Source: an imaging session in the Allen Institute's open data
# Seen but scored as missed: visual cortex in a mouse that braked but seldom licked in time

By the rules of its task, this mouse failed. It was meant to lick whenever a flashing picture changed, and it did so in time on 25 of 271 changes. Yet its visual cortex carried the identity of the new picture on 245 of the 246 misses, and answered those changes with a response nearly twice the usual size. The legs reacted too. About a fifth of a second after a "missed" change the running mouse often began to brake. Usually no lick followed, and when one did, it tended to arrive just after the deadline. Much of the failure therefore seems to lie after seeing, in turning a change signal into a lick.

The session holds a second surprise. One deep group of cells in a higher visual area responded earlier than most cells in primary visual cortex. It also held nearly half of the reliable cells, and about half of the cells that fired when an expected picture did not appear.

## The circuit and the experiment

Primary visual cortex (V1) receives the main visual pathway from the thalamus. The lateromedial area (LM) lies beside it and is usually placed one step higher in the hierarchy. In both, excitatory neurons carry the messages that go on to other areas, while local inhibitory neurons regulate when and how strongly they fire.

Two-photon imaging followed 932 excitatory cells, each carrying the calcium indicator GCaMP6f, about 11 times a second. Of these, 550 lay in V1, at 75, 169, 275 and 365 µm below the surface, and 382 lay in LM, at 75, 169 and 275 µm. A fourth, deeper LM recording was unusable. A "response" below is a rise in fluorescence. Averaged over all cells, it includes a good deal of glow from the neuropil, the mesh of fibres around them. An "event" is a calcium transient large enough to detect, and probably often reflects a burst of spikes.

The mouse, an adult male, was head-fixed and free to run. For an hour, one of eight natural pictures flashed for 250 ms every 750 ms, repeating until another took its place. A lick between 150 and 750 ms after a change earned water, and a premature lick postponed the change. The mouse knew the pictures from 28 earlier sessions, but this was its first session with omissions: 181 flashes were simply left out. Five minutes of grey screen came before and after the task, and a short film closed the session.

All measurements come from this one session. Published work is named as such, and the mechanisms are proposals.

## 1. The mouse reacted to changes that it was scored as missing

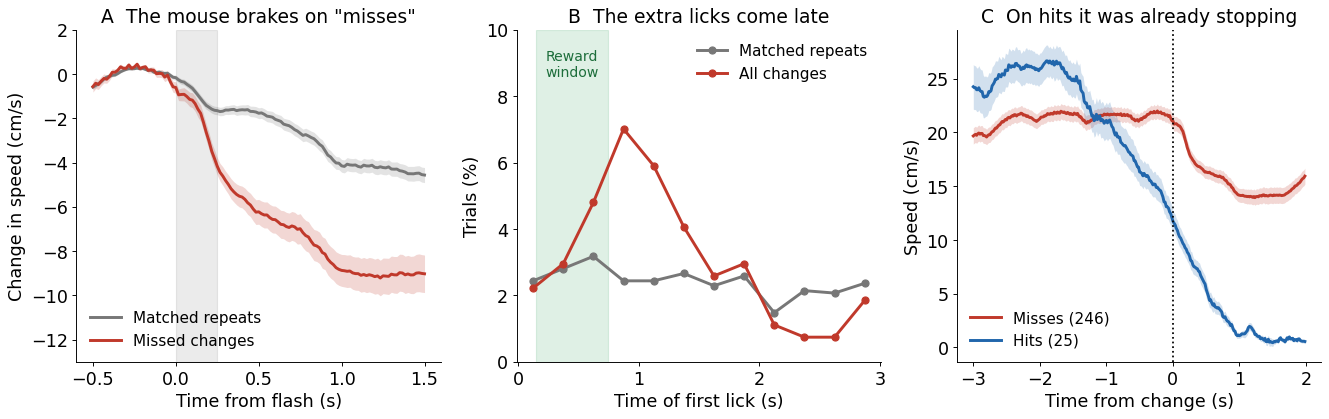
The mouse ran for 83% of the task, and it slowed almost to a halt in order to lick. On the 224 misses that found it running, at 24 cm/s on average, it lost 6.2 cm/s in the period 0.3 to 0.75 s after the change. After repeated flashes matched for speed, acceleration and time of session, it lost only 1.9 cm/s (panel A). The extra braking was 4.2 cm/s, with a 95% interval of 3.2 to 5.3, and was evident by about 200 ms. Extra braking remained on misses with no lick at all in the next three seconds.

Licks also carried news of the change, but late (panel B). Before the deadline, the mouse licked after 10% of changes and 8% of matched repeats, no reliable difference. In the following 750 ms it began licking after 17% of changes and 7.5% of repeats. The faster it had been running, the later the lick came (rank correlation 0.59), as was also true of licks after repeats.

Many hits, in turn, look like luck. On 21 of the 25, the mouse was already slowing before the picture changed, compared with 37% of misses (panel C).

Mice in this task typically stop running to lick (Garrett and colleagues, 2020, eLife). The time needed to stop probably explains the late licks, and this mouse hit none of the 107 changes that came at over 25 cm/s. But lateness accounts for only a minority of the misses, since 70% of them drew no lick within three seconds. Nor did standing still help. Of 23 changes that found the mouse at or near a standstill, mostly early in the session, it hit one. Low motivation may have contributed, and the braking could be an orienting reflex as much as a learned preparation to drink.

## 2. The cortical change signal lasts one flash

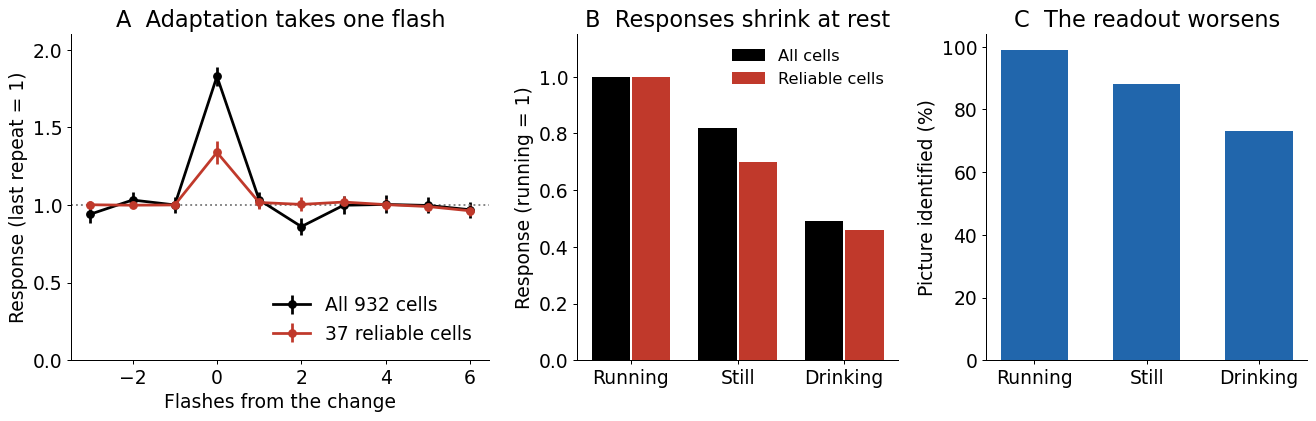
A new picture evoked 1.8 times the population response of the last repeat, allowing for the fading glow of the flash before (panel A). The factor was 1.7 in V1 and 2.0 in LM. In 37 reliable cells that respond promptly to a preferred picture, it was 1.3. By the second flash the advantage was gone: those cells were back at their adapted level and stayed there. The wider population returned just as quickly, then dipped to about 0.85 on the third flash, when the mouse had often slowed.

The population's activity separated missed changes from repeats with a score of about 0.9, where 0.5 is chance and 1 is perfect. The score was nearly as high on misses with no braking. So braking did not produce the signal, and the signal did not guarantee braking.

The probable mechanism is adaptation. Each picture weakens the pathway it uses, and a new picture arrives through a rested one. Hu and colleagues (2021, PLoS Computational Biology) showed that a network with depressing synapses can solve this task and make mouse-like errors. This account predicts that a pause should partly restore the response, and it did, modestly. After one omitted flash, the same old picture evoked about 1.15 times its previous response, both in the population and in the reliable cells. No more than about half of the adaptation thus wears off when the gap grows from 0.5 to 1.25 s.

Whether these particular cells trigger the braking is unresolved. Three pictures slowed the mouse by 8 to 11 cm/s and the other five by 3 to 5. The pictures that best drove deep LM tended to cause the most braking (correlation 0.7 to 0.8), with no consistent relation in V1. But that rests on eight pictures and is one of several comparisons. For a given picture, a larger early response in deep LM went with slightly harder braking from trial to trial (correlation about 0.2), while the V1 response showed no reliable link.

## 3. Stopping turns the visual response down

Relative to running, the population response to a repeated picture fell to 82% when the mouse stood still and to 49% while it drank (panel B above). The reliable cells fell to 70% and 46%, and 35 of the 37 responded less during drinking. Information went with it. The cells' events identified the picture on 99% of flashes during running, 88% during stillness and 73% during drinking (panel C).

This gives an upside-down result: the population responded less on hits than on misses. A change evoked 1.9 times the repeat response on misses, but only 1.3 times on hits. The likely reason is that hits occurred when the mouse was already stopping. Ordinary repeats that fell just before a spontaneous lick were also weakened, by about a third. The reliable cells differed less, at 1.4 on misses and 1.2 on hits, and the new picture could be identified on all 25 hits.

The brain shifts when a mouse stops and licks, which could dim cells artificially. But the response of the neuropil should be much less sensitive to small shifts, and it also halved during drinking. The eye stayed open, and the pupil narrowed by about 8%. Allowing for pupil size and sideways brain movement left most of the reduction in place.

Running is known to increase V1 responses (Pakan and colleagues, 2016, eLife) and to improve coding across visual areas (Christensen and Pillow, 2022, Nature Communications). A withdrawal of movement-related and arousal-related drive is the probable cause here. This mouse's cortex represented pictures best while it ran, a state it had to leave in order to report them.

## 4. A few dependable cells carry most of the picture

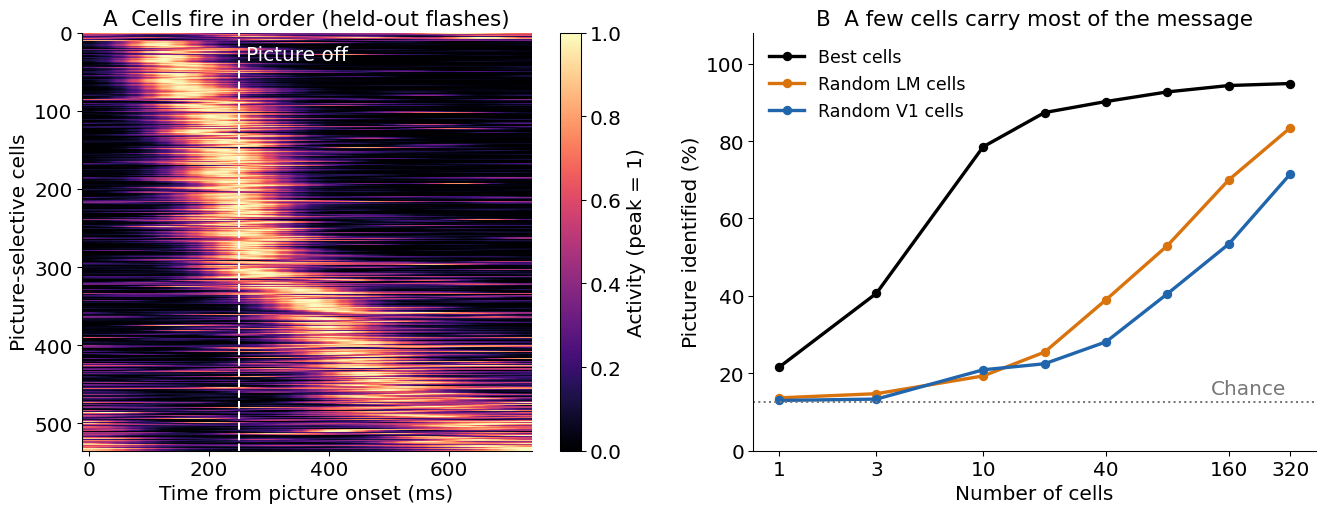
Of the 932 cells, 536 (58%) distinguished among the pictures more than chance allows. This was not borrowed from surrounding tissue, since 510 of them stayed selective with the neuropil's contribution removed. Most were very unreliable, though. The typical selective cell produced an event on 7% of the flashes of its favourite picture. Only 62 cells, called reliable here, did so on more than a quarter. On an average flash, fewer than 3% of all cells produced an event.

The whole population identified the picture on 95% of held-out flashes, against 12.5% by chance. Forty random cells reached 33%, and 320 reached 78%. The ten best cells, chosen on other flashes, roughly matched those 320, and the best twenty reached 87% (panel B). Counting small fluorescence changes as well as clear events raised the scores but kept the contrast: 91% for the ten best cells and 90% for 320 random ones. The weak majority was still useful, giving 78% with all 62 reliable cells left out.

Averaged over many flashes, the cells fired in a repeatable order (panel A). A cell's peak time typically differed by only about 25 ms between separate halves of the data. Most peaked during the picture or as it ended, but 38% peaked at least 100 ms after it had gone, probably driven by its disappearance or by release from inhibition. The events in a single imaging frame identified the picture 82% of the time at 150 ms after onset, and still 45% of the time at 500 ms.

The code changed modestly over the hour. During running, responses in the last twenty minutes were 13% smaller in the reliable cells, and 21% smaller overall, than in the first twenty. A readout learned in the first period was still 87% correct in the last. Some of the decline may come from the eye, which became hard to track near the end.

A high firing threshold could explain such an unequal code. The few cells whose inputs closely match a picture would cross it on many flashes, and the many partial matches only now and then.

## 5. Deep LM responds ahead of most of V1

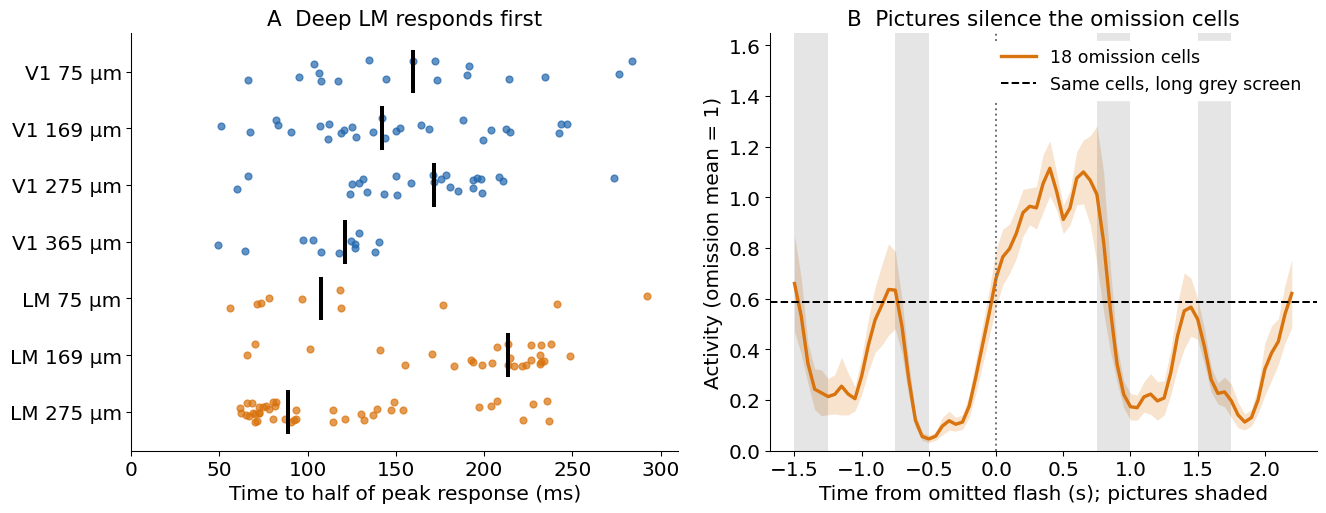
A simple hierarchy predicts that V1 responds first and LM follows. Among cells with a clear response to picture onset, however, the 42 at 275 µm in LM reached half of their peak at a median of 89 ms. The 81 in V1 took 144 ms, although the deepest of them, at about 120 ms, were not reliably slower than deep LM. The 27 cells at 169 µm in LM, only about a tenth of a millimetre above the fast group, took 214 ms (panel A).

These times are finer than one imaging frame because thousands of flashes fell at different moments within the frame. They include the indicator's lag, so the differences mean more than the absolute values. The two LM depths were scanned simultaneously, which rules out a clock offset between them. Cells with responses of similar size showed the same gaps. The neuropil gave the same leader with smaller margins: 71 ms in deep LM, 103 to 128 ms in V1 and 130 ms in LM at 169 µm.

Deep LM was also unusually dependable. It held 15% of the recorded cells but 28 of the 62 reliable ones, whereas LM at 169 µm had one reliable cell among 183. Forty random cells identified the picture 48% of the time in the deep group and 22% of the time in the group above it. The deepest V1 cells did as well as deep LM, at 47%, and 6 of those 44 were reliable. Depth mattered more than the difference between LM and V1.

The deep LM cells probably lie in or near layer 4, where ascending input arrives, though depth alone cannot fix the layer. They need not bypass V1. Twelve of the 81 V1 cells reached half-peak within 100 ms, and a fast minority like this could drive them. Direct thalamic input is another possibility. Nor is there a tidy progression from deep to shallow, since ten cells at 75 µm in LM were also quick, at 107 ms. The imaged patches may have viewed somewhat different parts of the pictures, so this ordering should not be assumed for the two areas as a whole.

## 6. Omission cells are cells that pictures silence

The mouse's first omissions caused no general alarm among its excitatory cells. The population produced 2.3 events per cell per minute during an omission, compared with 2.4 late in an ordinary gap. Only 18 cells (2%) were clearly more active during an omission than during a normal flash cycle, and each fired on 6% to 44% of omissions. A more lenient count adds about ten. Roughly half or more lay in deep LM, where cells produced events twice as often as average, making such effects easier to detect. The rest were scattered through both areas, a few as shallow as 75 µm.

Their behaviour on ordinary flashes explains much of the effect (panel B above). Pictures pushed them down, on average to about 13% of their activity on a long grey screen. They had largely recovered by the end of the gap, and then the next picture silenced them again. When the picture failed to come, the climb simply continued. On held-out omissions, such cells were about four times as active as in a normal cycle, but on average only 1.4 times as active as on the long grey screen. Their omission activity was nearly three times greater during running than at rest.

The simplest mechanism is release from picture-driven inhibition, with a modest rebound. It needs no prediction of the missing picture. Consistent with this, the earliest omissions, which should have been the most surprising, evoked no special response. If anything, the activity grew over the hour. The population kept only a faint trace of the preceding picture, which could be identified on 16% to 22% of omissions. A contribution from expectation cannot be excluded, because the flash rhythm never varied.

Garrett and colleagues described a similar pattern of suppression and ramping in the VIP class of inhibitory neurons, and found ramping to be rare in upper-layer excitatory cells. This session agrees about the upper layers, and shows a small, mostly deeper excitatory population that behaves like those VIP cells. A shared input is one guess at why.

## 7. The quiet cells can be woken

An hour of familiar pictures barely altered the total amount of activity. Cells averaged 2.9 events per minute during the task, and 2.6 to 3.0 on the grey screen. The pictures mostly rearranged which cells fired, and when.

The closing film doubled the rate to 5.6 events per minute, at the same average running speed, and 80% of cells became more active. In all, 444 cells fired at repeatable moments in the film, including 41% of those with no preference among the eight pictures. Three quarters of all cells were therefore visually selective in at least one setting.

The sparseness seen during the task thus partly reflects what was shown, and is unlikely to come from fading or unhealthy cells. The film offered motion, far more variety and less repetition, and any of these could have recruited the quiet cells.

## What this session suggests

Excitatory cells in V1 and LM supplied a fast, accurate account of the picture, and marked changes with one enlarged response. They did so even though the mouse earned almost nothing from it. A small set of dependable cells, nearly half of them in deep LM, carried much of that account, and its strength rose and fell with the animal's movement. Judged by rewarded licks alone, the mouse seemed hardly to see the changes. Its cortex and its running both show that it registered many of them.

